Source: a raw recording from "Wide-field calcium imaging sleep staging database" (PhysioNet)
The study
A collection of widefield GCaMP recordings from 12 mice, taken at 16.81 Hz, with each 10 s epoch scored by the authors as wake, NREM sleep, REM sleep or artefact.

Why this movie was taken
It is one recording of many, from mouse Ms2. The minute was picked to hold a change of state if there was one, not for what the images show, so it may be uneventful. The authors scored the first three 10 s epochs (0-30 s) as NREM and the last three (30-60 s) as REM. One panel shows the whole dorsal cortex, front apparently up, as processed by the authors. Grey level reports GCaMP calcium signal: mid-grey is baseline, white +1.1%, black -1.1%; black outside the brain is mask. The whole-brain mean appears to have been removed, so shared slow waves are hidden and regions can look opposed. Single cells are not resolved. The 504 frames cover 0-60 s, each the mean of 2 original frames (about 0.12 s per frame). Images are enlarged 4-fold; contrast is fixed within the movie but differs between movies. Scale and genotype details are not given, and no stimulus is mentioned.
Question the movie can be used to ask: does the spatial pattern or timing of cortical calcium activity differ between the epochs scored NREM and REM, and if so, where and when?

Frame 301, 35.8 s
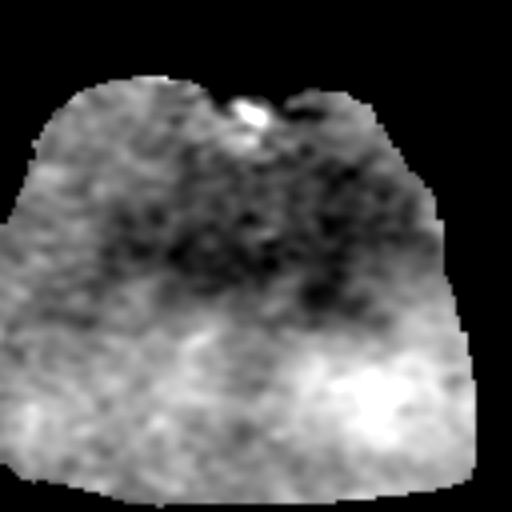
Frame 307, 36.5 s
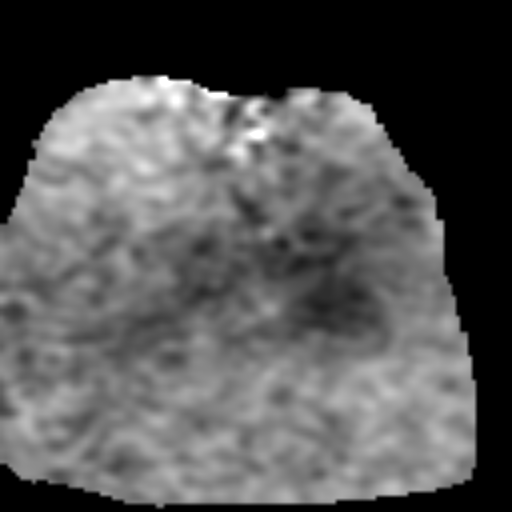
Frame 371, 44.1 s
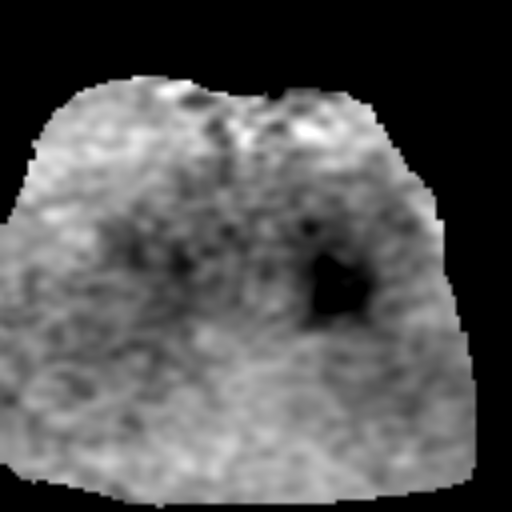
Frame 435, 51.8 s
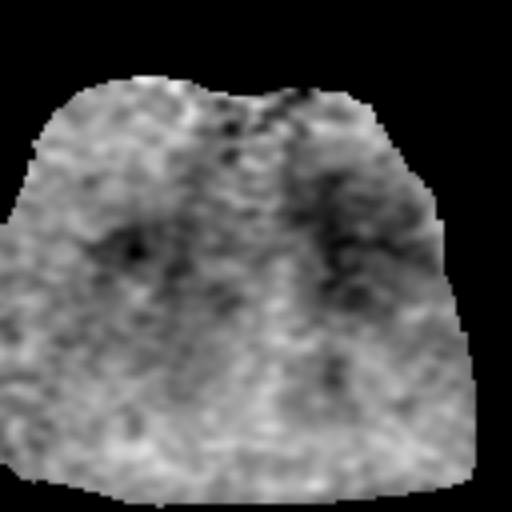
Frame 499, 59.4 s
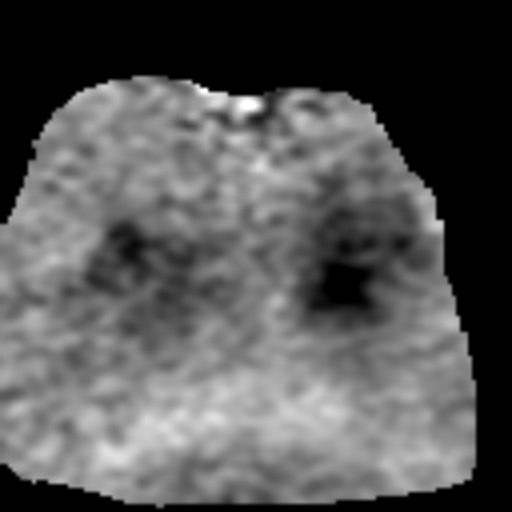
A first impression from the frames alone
The REM-scored half seems to pass through three successive patterns, each with a different region opposing the same sensorimotor low. Seen in frames: while sensorimotor cortex is low, the most raised region changes. It is mainly posterolateral (probably visual) cortex of one hemisphere at about 33-38 s (34.1, 35.8, 37.6 s). It becomes frontal (probably motor) cortex on both sides at about 42-44 s and again near 49.5 s. It is a posterior-medial band with a probable retrosplenial strip from about 51 s (54.6, 56.4, 59.9 s). The notes treat these as separate fluctuations. Inference: removing the mean spreads a compensating offset broadly and would not by itself move the opposing region from visual to frontal to posterior-medial. REM may therefore have a succession of drives here, perhaps phasic visual first and retrosplenial later. Established: REM contains phasic and tonic periods. One episode cannot show a fixed order, and slow drift could contribute.

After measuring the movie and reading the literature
Three successive REM patterns: seen once, not repeated
In one sleep minute the brightest cortical region moves from visual to frontal to posterior-medial cortex while sensorimotor cortex stays dim, but neither of the two other recordings scored as entering REM shows this order, so it is not evidence of successive REM stages.

The proposed order appears in 1 of 3 minutes scored as passing from NREM to REM: this one, and neither of the other two. The tests that would link it to phasic or tonic REM (EEG, muscle, eyes, reflectance, many episodes) cannot be run here.

What is seen is real. Sensorimotor cortex on both sides falls relative to the rest, from about +0.3 to +0.5% to about -0.5 to -0.6%. Meanwhile the brightest point moves from right posterolateral, probably visual, cortex at 33-37 s to frontal cortex around 42-45 and 49-50 s, then posterior-medial cortex from 52 s. The last phase coincides with a dark posterior edge, but survives when that edge is excluded and outlasts it. Mean subtraction adds one offset per frame and cannot move the peak, though it hides whether a 'raised' region is active or only less reduced. Averaging two frames cannot produce phases lasting seconds. The excerpt is one minute, which is exactly what makes a chance order look like a sequence.

The staging is also untidy. The posterolateral lead begins at about 21-28 s, in epochs scored NREM, frontal cortex leads at about 28-32 s, and frontal and posterior-medial leads alternate at 46-52 s.

The strongest evidence against a fixed order is the lack of repetition. In Ms2_fc9, the same mouse, posterior-medial cortex leads first and right posterolateral cortex mainly after 37 s, the reverse of visual first. In Ms6_fc3 posterior-medial cortex leads every bin from 32.5 s while frontal cortex is low. The visual pattern also fills much of 37-54 s in mostly wake Ms2_fc8.

A statistical test agrees but is weak. The three-part split is no better than phase-randomised slow fluctuation (p=0.80 to 0.82; p=0.30 without regression), yet a matched control found an injected sequence only at 75 grey levels, not 50. It is not decisive.

The posterior-over-sensorimotor pattern is known. PMC9653484, which I opened, shows visual and retrosplenial dominance in REM, rising beforehand, fluctuating, and higher in phasic REM, often spreading from retrosplenial cortex. PMC9705305 shows phasic cortical bouts in rats. Only the frontal interlude and this order are left as new, from a single minute.

I conclude (inference, about 0.75) that this is an ordinary REM transition with slow regional fluctuations in incidental order. Variable REM substates remain possible (about 0.15); a fixed succession is unlikely (about 0.04). The source record has no paper text.

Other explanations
1. Fixed succession of REM drives (visual first, retrosplenial later), 0.04. For: order in 1 of 3 minutes. Against: 0 of 2 others, one with the reverse visual/posterior-medial order; first pattern begins in NREM.
2. Variable-order REM substates (phasic/tonic), about 0.15. For: PMC9653484 finds PC1 of REM higher in phasic REM and after P-waves. Against: untested here; a similar visual pattern occurs in a mostly wake movie.
3. Motion or blood signal making the pattern, about 0.05 as the main cause, perhaps 0.2 as a contributor. For: edge patch to about -0.8% and vessel texture; large sleep blood-volume changes (PMC7758068). Against: band survives edge exclusion and outlasts the edge event. Reflectance not available.
4. Mean subtraction alone, about 0.01. It adds one uniform offset per frame and cannot move the peak (inference).
The first reader's point 4 is therefore right, but ruling it out does not establish a succession of drives.

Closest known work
PMC9653484 (opened), nearest: cortex-wide calcium imaging of sleeping mice. Same: visual and retrosplenial high, motor suppressed in REM; the pattern rises in the 20 s before REM, fluctuates, and is higher in phasic REM. Captions of Fig. 4b,c suggest they plot such dynamics. Differs: the passages read give no visual-frontal-posterior-medial order; the spread it describes starts in retrosplenial cortex. Left as new: only the frontal interlude and this order, in 1 of 3 minutes.
PMC9705305 (opened): rat functional ultrasound; cortical REM activity in phasic bouts, stronger medially and posteriorly, with a regional sequence. Differs: blood volume, not this order.
PMC7758068 (opened): large blood-volume changes in mouse sleep; relevant to contamination only.
PMC8219679 (not opened, seen): hippocampus-retrosplenial interaction in phasic REM, rat.

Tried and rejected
Cannot be run: EEG/EMG/eye correlation, reflectance, unsubtracted signal, all REM epochs of 12 mice. These are the tests the substate claim needs.
Run: fixed ROIs; blind peaks; clustering after regressing out the sensorimotor low, which gave 7 runs, not 3; surrogate order test with controls; templates; edge exclusion.
Rejected: the posterior edge as source of the last phase, which I had suspected from r=-0.82.
Against my reading: edge-excluded phases persist; matched control missed 50-level sequences; right frontal rises to +0.53% in the last bin of Ms2_fc9, tied with posterolateral +0.54%. Of eight half-minutes tested, Ms2_fc8's late wake half segmented best (p=0.02, uncorrected). Templates are soft, r 0.54-0.75. Ms6 ROIs were placed by eye.

